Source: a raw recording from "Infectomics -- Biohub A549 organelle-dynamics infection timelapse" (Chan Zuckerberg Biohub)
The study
Live A549 human lung adenocarcinoma cells carrying fluorescent reporters are imaged in 3D over time on a light-sheet and label-free microscope, in three conditions: uninfected, dengue virus (MOI 5) and Zika virus (MOI 5), with 81 fields each.

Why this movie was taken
It is one of many uninfected control fields (no virus or vehicle added), collected for comparison with the infected wells; it was not chosen for what it shows. Left panel: fluorescence, green = CAAX-mScarlet (plasma membrane), magenta = H2B-IFP (nucleus). Right panel: label-free phase of the same field, one plane. 11 frames, 120 min apart, from 5 h to 25 h after the other wells were infected (taking the archive's 'hours post perturbation' as the first frame); 0.260 µm per pixel. Fluorescence is a projection that may not span the whole cell depth, reduced in size, shown at gamma 0.7 and fixed contrast; the brightest parts can saturate. No bleaching, drift or focus correction was added. Fields of one well can overlap, so they are not independent replicates.

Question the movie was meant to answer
How do the shape, position, number and membrane and nuclear appearance of uninfected cells behave over these 20 h, as a baseline for the infected wells?

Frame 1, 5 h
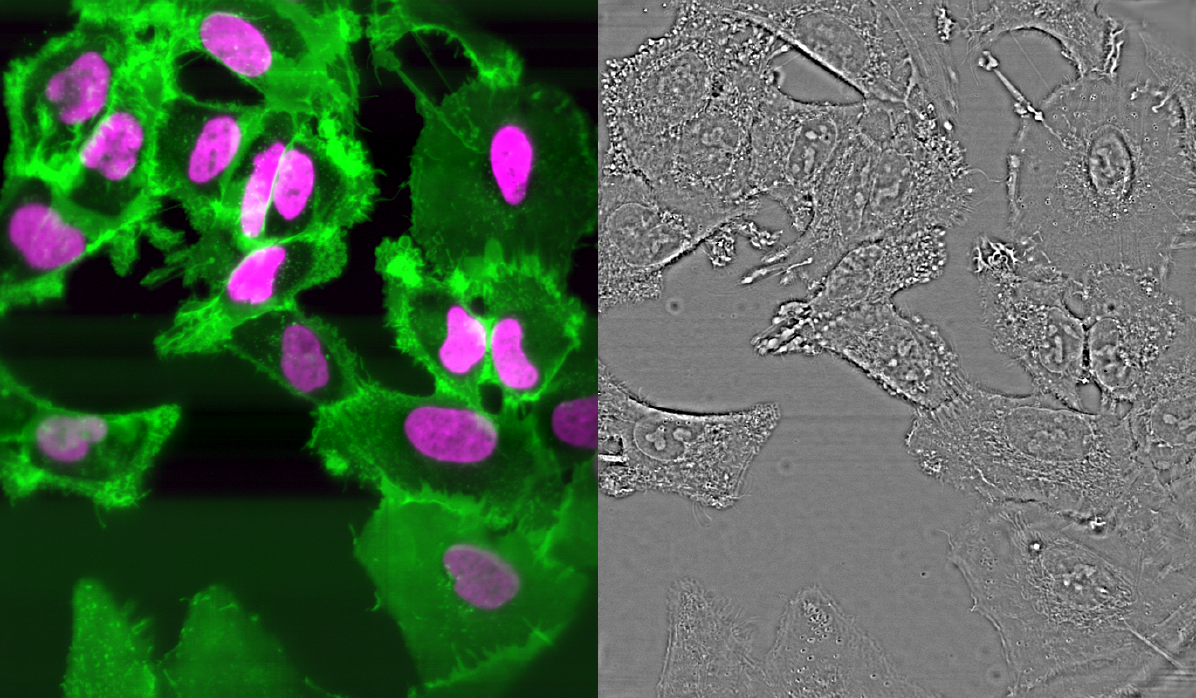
A549 cells are lung carcinoma cells that keep some epithelial habits: they spread on the substrate, hold neighbours at contacts, and crawl by pushing out actin-driven membrane at free edges. CAAX-mScarlet, held in the membrane's inner leaflet by a lipid tail, reports surface, folds and some internal vesicles. H2B-IFP sits in nucleosomes and reports chromatin, so it can reveal division or death. With no virus added, this field tests how much cells move, reshape and multiply by themselves, the baseline for judging dengue and Zika effects.

At 5 h the cells form loose, subconfluent islands with open substrate to move into. CAAX signal is strongest in ruffled, fringed free margins and along contacts, where folded or apposed membranes stack up; widely spread cells look dimmer, through thinness or lower expression. Puncta beside several nuclei are probably endosomes or other trafficking membrane. All visible nuclei are in interphase, with smooth outlines and H2B-poor holes matching the nucleoli seen in phase; none shows condensed mitotic chromosomes or fragmentation. Two closely paired sets of nuclei, each split by a membrane line, may be recent sisters, though crowded neighbours would look the same. A lobed nucleus and uneven H2B levels show that healthy-looking controls already vary.

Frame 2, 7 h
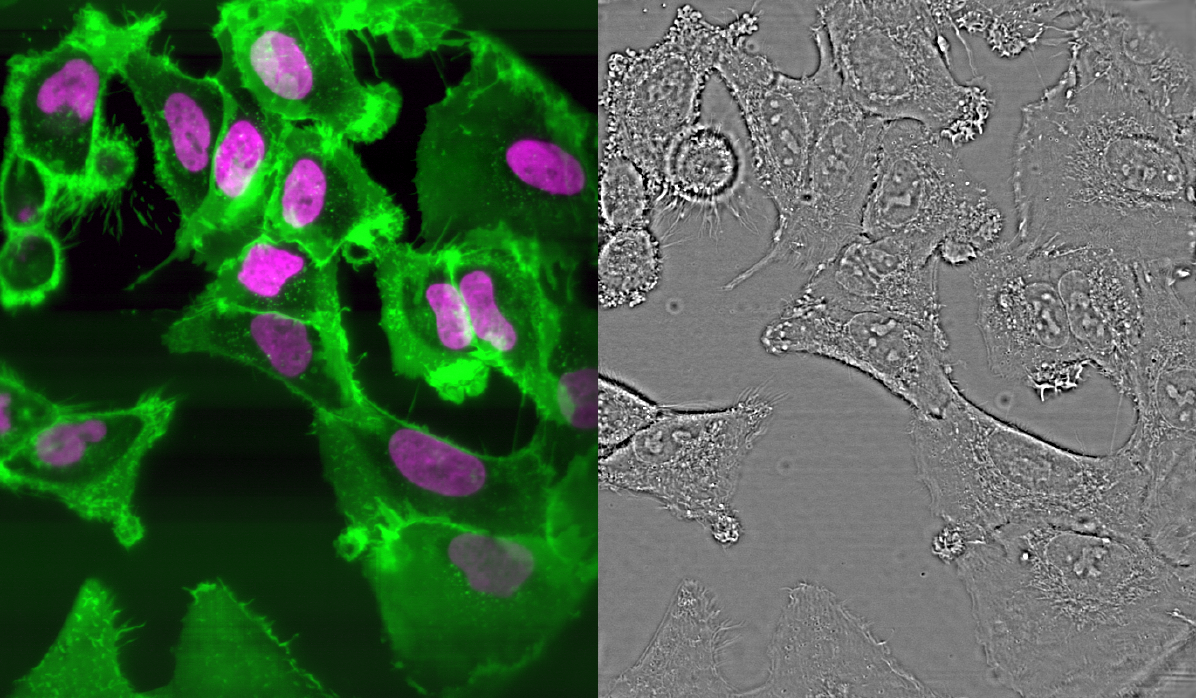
Uninfected cells are changing shape and rearranging quickly, and at the edge of the upper-left island some have rounded up from the substrate. One cell, probably the flat one whose nucleus sat there at 5 h, is now a compact ball with spiky membrane strands fanning from it. These look like retraction fibres, strands held by old adhesions as the cell body contracts. Mitotic rounding is a likely cause, but detachment or early death remains possible: its H2B is only a diffuse glow, perhaps because the chromatin of a tall cell lies outside the projected depth. Nearby, two adjoining round cells stand where one large nucleus lay at 5 h. Each holds a small, faint H2B cluster beside their shared boundary, one of them split into finger-like pieces, as compact chromatin would look soon after segregation. They are therefore probably new daughters, though anaphase was not caught.

Elsewhere the paired nuclei in this island have moved apart, while the other pair stays together. Bright ruffles have shifted to new margins, and one cell trails a thin tail, suggesting active protrusion and rear retraction. The broad, flat cells changed less, although one nucleus moved and turned.

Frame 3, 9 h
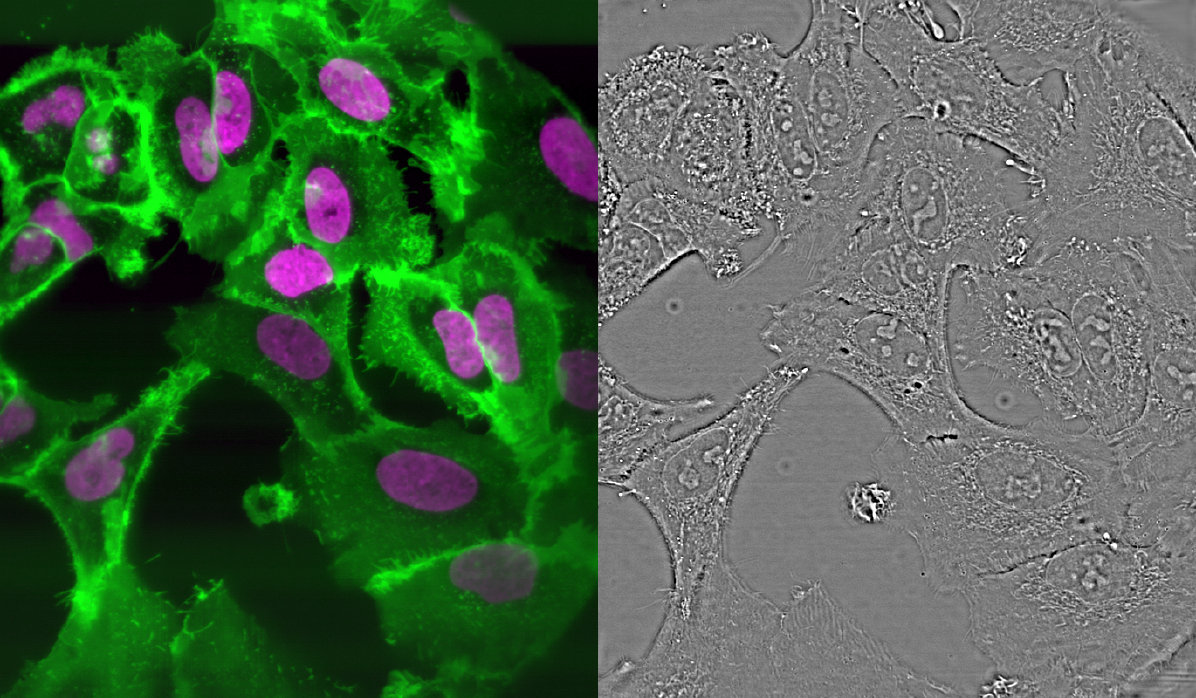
The suspected division now has better support: the two adjoining round cells at the left edge have flattened, and two neighbouring nuclei with clear H2B signal have appeared there, as expected of daughters rebuilding adhesions and interphase nuclei. Anaphase was not caught, so this remains an inference. Where the spiky ball stood there is now a cell with small, patchy H2B bodies ringed by heavily folded CAAX membrane. It may be respreading after mitosis, carry an abnormal nucleus, or be dying.

Other cells are spreading into open substrate. Fringed margins have narrowed the gap between the central island and the broad cell beside it, and the lower-left cell has stretched two long arms toward neighbours, probably through new adhesion and traction. The two upper nuclei now side by side across a membrane are a new pairing: one member of the 5 h pair has met a former neighbour, while its old partner has moved toward the centre. Cells thus exchange neighbours within hours, and proximity is weak evidence of sisterhood. A CAAX-rich clump without visible H2B lies alone on the substrate, probably shed or left-behind membrane.

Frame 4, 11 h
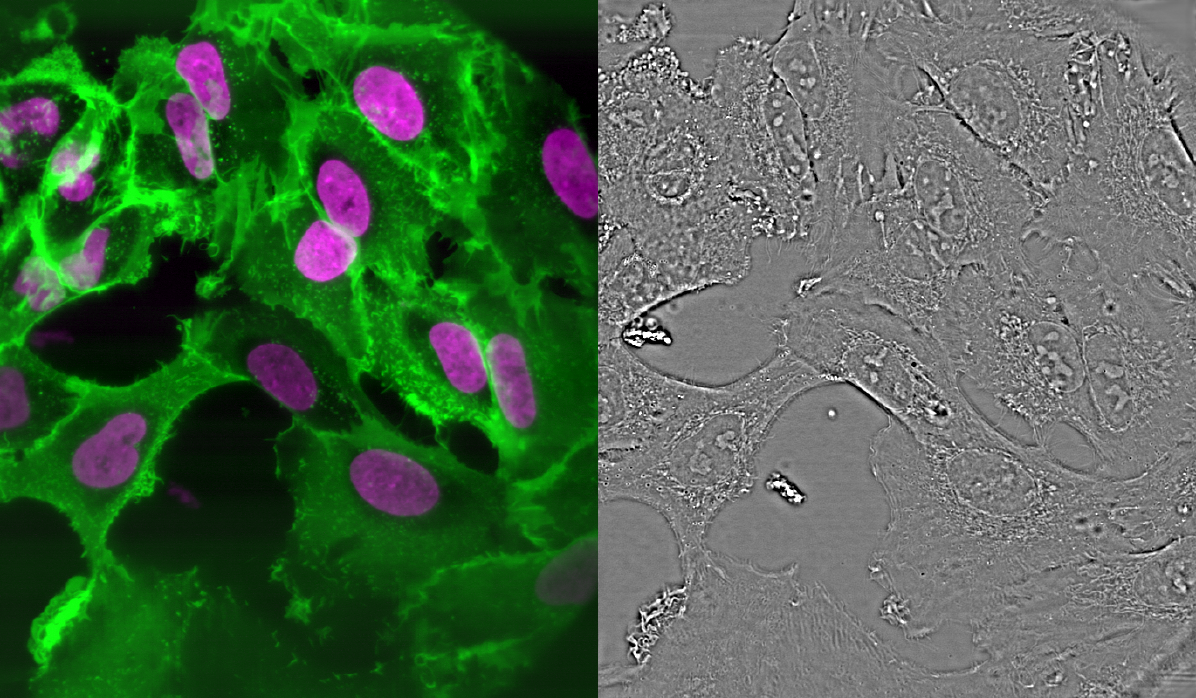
The cells are turning tentative contacts into a tensioned, more connected sheet. The lower-left cell's arm, a ruffled tip just reaching the central dim-nucleus cell at 9 h, is now a broad bridge with smooth, concave free edges. Such arcs usually reflect contractile actin pulling between anchored points. Spreading neighbours have also narrowed the gap beside the right-hand pair to small openings.

Nuclei are shifting within the sheet: the two central ones now meet at a bright membrane boundary, and the upper pair has slid lengthwise. These two central nuclei came together by movement, further showing that closeness does not identify sisters. The cell with patchy H2B remains attached, with a larger irregular, lobed signal under folded membrane. That makes rapid disintegration less likely, but leaves delayed recovery or an abnormal nucleus open.

The isolated CAAX-rich clump is gone from its site. Nearby phase-bright debris carries faint H2B-channel signal, possibly dead-cell material or autofluorescence, but its origin is unclear. No mitotic chromosomes are visible.

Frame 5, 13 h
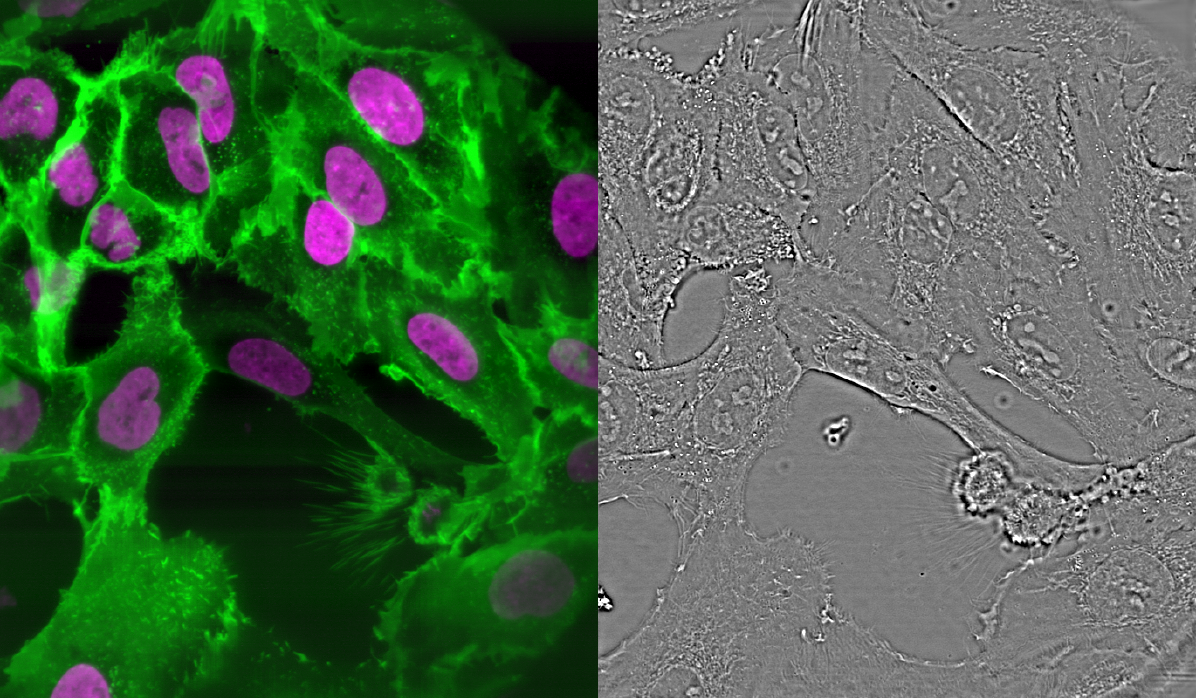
The broad, flat cell below the centre has given up its spread shape and has probably divided. Its interphase nucleus at 11 h is gone, and near its former position sit two adjoining round bodies, tall and granular in phase. CAAX-rich retraction fibres fan from them across substrate the cell had covered, marking adhesions that outlast the retreat of the cell body. Rounding gives a spindle room to work, and two equal-looking bodies fit cytokinesis better than simple detachment. H2B is barely visible in them, as in the round pair at 7 h, probably because their chromatin lies outside the projected depth; blebbing death is not excluded.

Its retreat reopens substrate and leaves the central dim-nucleus cell drawn into a long, thin strap. The lower-left cell has swung its extension up to the island. The right-hand paired nuclei have now parted. In the island, the formerly patchy nucleus appears fuller and more coherent, favouring recovery over death, although a neighbour's nucleus remains lobed.

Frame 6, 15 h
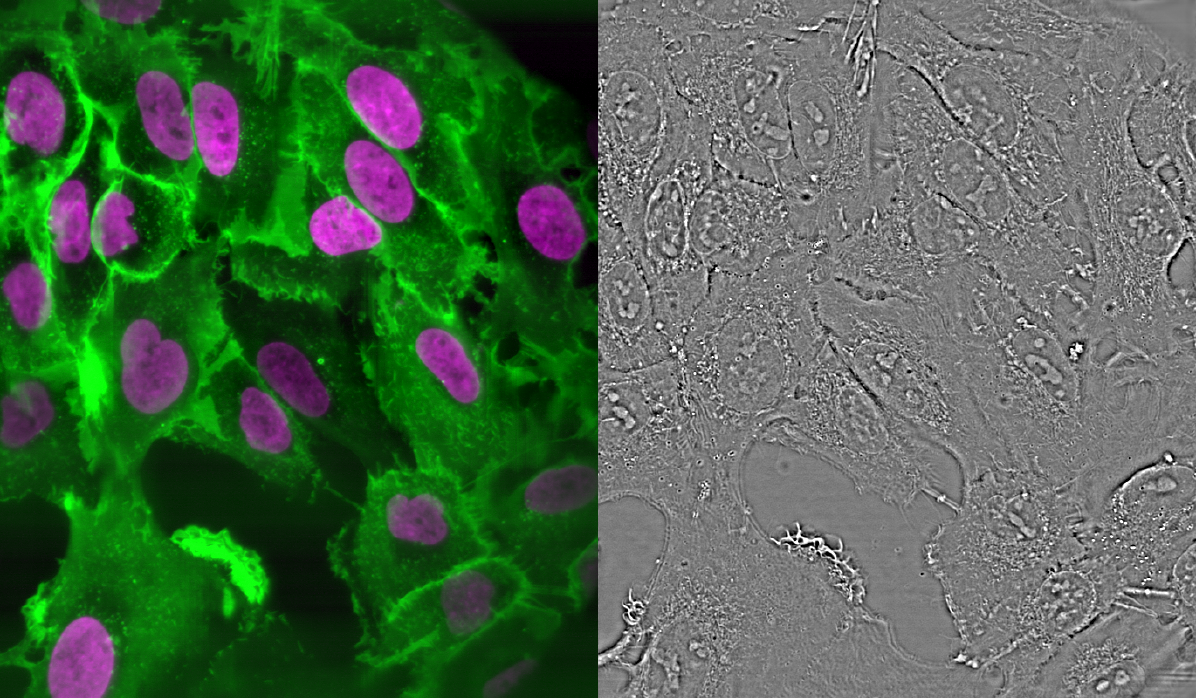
Two divisions now look complete. Below the centre, the two round bodies and their retraction fibres are gone, and flattened cells with H2B-clear interphase nuclei have taken their place. One lies against the central dim-nucleus cell, the other across the gap in a cell with a fringed, spreading margin. Each carries roughly half the H2B signal of the vanished nucleus, as equal segregation predicts. A fine CAAX strand between them could be a remnant of their separation or simply a stretched adhesion. Recovery of spread shape within two hours argues strongly against blebbing death.

The broad cell at lower right has probably divided too. Its large nucleus, about 300 µm², is gone, and one of about 175 µm² with the same faint H2B level lies near its place. Parallel CAAX strands and a phase-bright rod with a central node, resembling an intercellular bridge with its midbody, tie this cell to one at the field edge, probably its sister.

The sheet is also closing up. The strap-like cell has broadened, and the opening beneath the upper-left island has filled. The broad cell at the lower edge has an intense, folded CAAX crest at its free margin, probably a ruffle lifting where protrusion outpaces adhesion. In the island, one nucleus is now smooth but its neighbour remains deeply notched.

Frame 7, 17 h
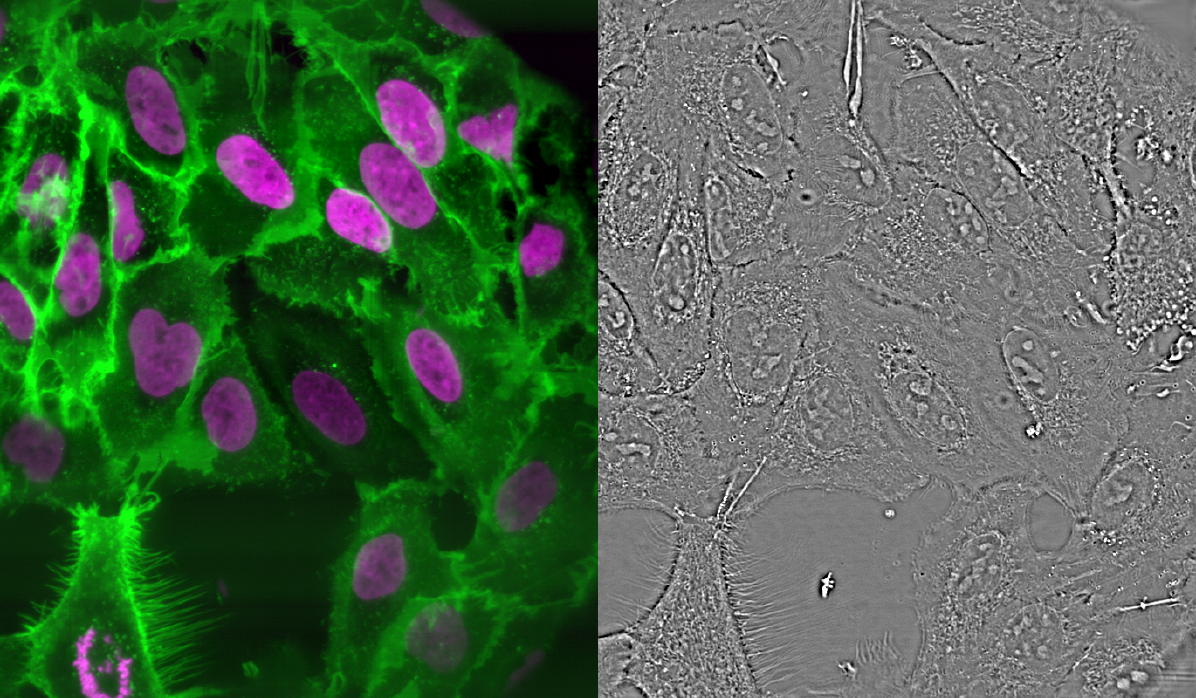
The broad cell at the lower edge has entered mitosis, giving the clearest view yet of mitotic chromosomes in this field. Its smooth interphase nucleus has become bright, condensed H2B clumps around a pale centre, most consistent with a prometaphase ring, although the field edge cuts it off. The cell is losing its spread shape at the same time: the folded crest is gone, its contact with the island has shrunk to a narrow neck with thin tethers, and CAAX-rich retraction fibres comb out from its side. Mitotic cells typically dismantle adhesions while cortical tension rises. This supports reading the earlier fibre-fringed round cells as mitotic.

Another cell, near the right margin, has just divided. Two smaller nuclei, about 180 and 145 µm², replace one of about 285 µm², and a fine H2B thread runs from the pointed corner of one toward a small peak on the other. This is most likely a stretched chromatin bridge, a strand left between sisters by imperfect segregation; in other human cells such bridges put daughter nuclei under tension and deform them (PMC12528419).

The two presumed daughters below the centre have moved further apart, and the fine strand between them is gone. The upper pair has separated. The original lower-left cell, its nucleus still notched, is now spread within the sheet.

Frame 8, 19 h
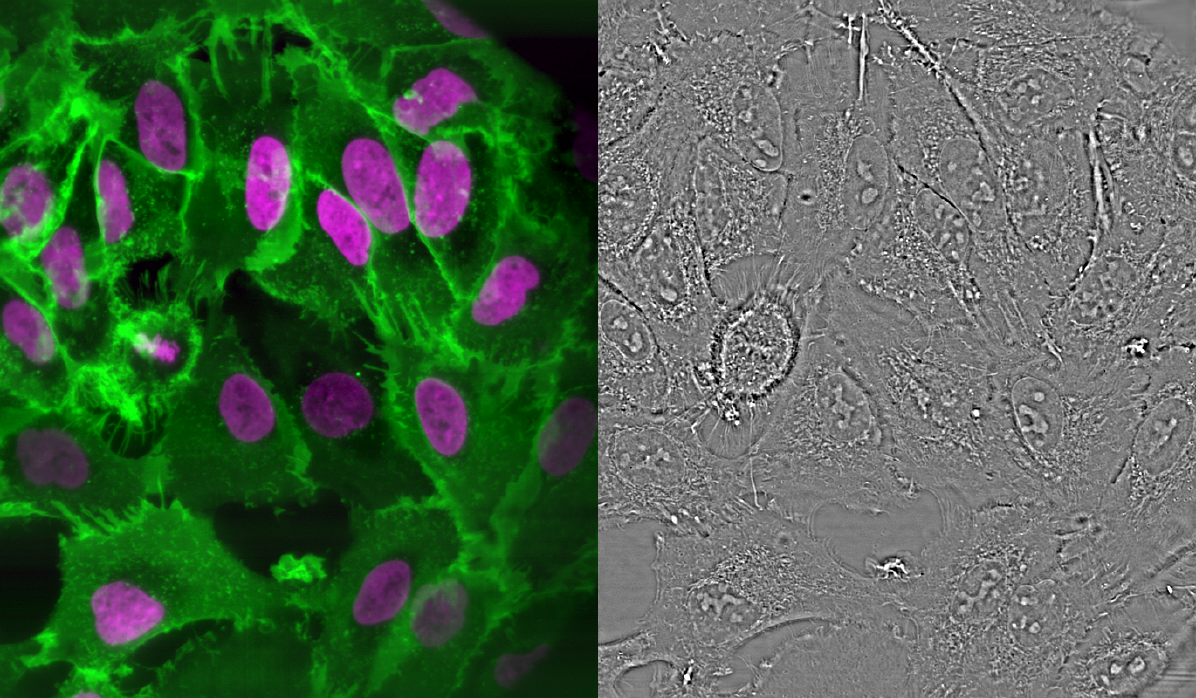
The original lower-left cell, whose nucleus has been lobed or notched since 5 h, has entered mitosis, so this odd nuclear shape was not a barrier to cycling. Its large nucleus has become one compact H2B bar, about 12 by 5 µm, most consistent with a metaphase plate seen edge-on, inside a tall, rounded body. CAAX-rich retraction fibres cross the openings left above and below as it withdrew from its neighbours. The notched island nucleus is in a different cell and remains in interphase.

The cell at the lower edge has left mitosis: an angular interphase nucleus has replaced its condensed clumps, and the cell has respread with a fringed edge against the island. H2B cut off by the field's lower edge is probably its sister, but cytokinesis was not seen.

The two right-hand daughters now have larger nuclei, about 240 to 255 µm², and broader cells, as expected in early G1. One still trails an H2B thread several micrometres long, so their chromatin bridge has probably broken or is still being drawn out. The central dim nucleus has rounded, with granular H2B and less distinct nucleoli, possibly early prophase. A folded, CAAX-rich clump on open substrate is probably shed membrane.

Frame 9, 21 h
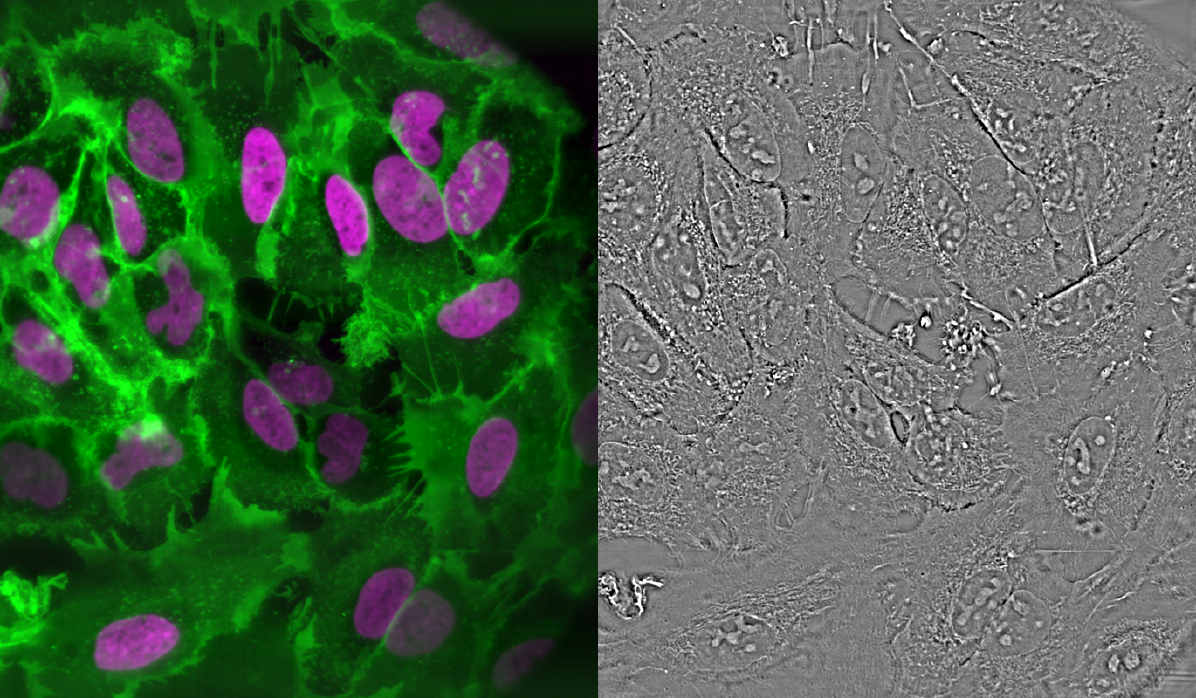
Two cells have probably completed division. The metaphase cell is gone, and two spread cells with decondensed, lobed nuclei lie on either side of its former site, joined by a folded, CAAX-rich boundary. Their nuclei lie about 40 µm apart along the line perpendicular to the metaphase plate, which fits daughters separated along the spindle axis, though anaphase was missed. Lobing can be transient as nuclear envelopes reassemble around chromosomes in early G1. Because the mother's nucleus was also notched, a persisting envelope or chromosome-segregation defect is possible too.

The central dim nucleus has been replaced by two smaller, similarly dim nuclei, one kidney-shaped, with a CAAX boundary between them. This supports the tentative prophase call, and the shared low H2B level fits each daughter inheriting the mother's weak reporter expression.

Of the right-hand daughters, one is now bean-shaped and keeps a short H2B thread, so the trace of its chromatin bridge has outlasted respreading. The daughter near the lower edge has re-elongated across most of the adjacent opening, and its nucleus is now smooth and oval, as expected of a cell settling into G1. A granular, CAAX-rich mass without clear H2B has appeared at the remaining central gap, possibly cell debris or shed membrane; its source is unclear.

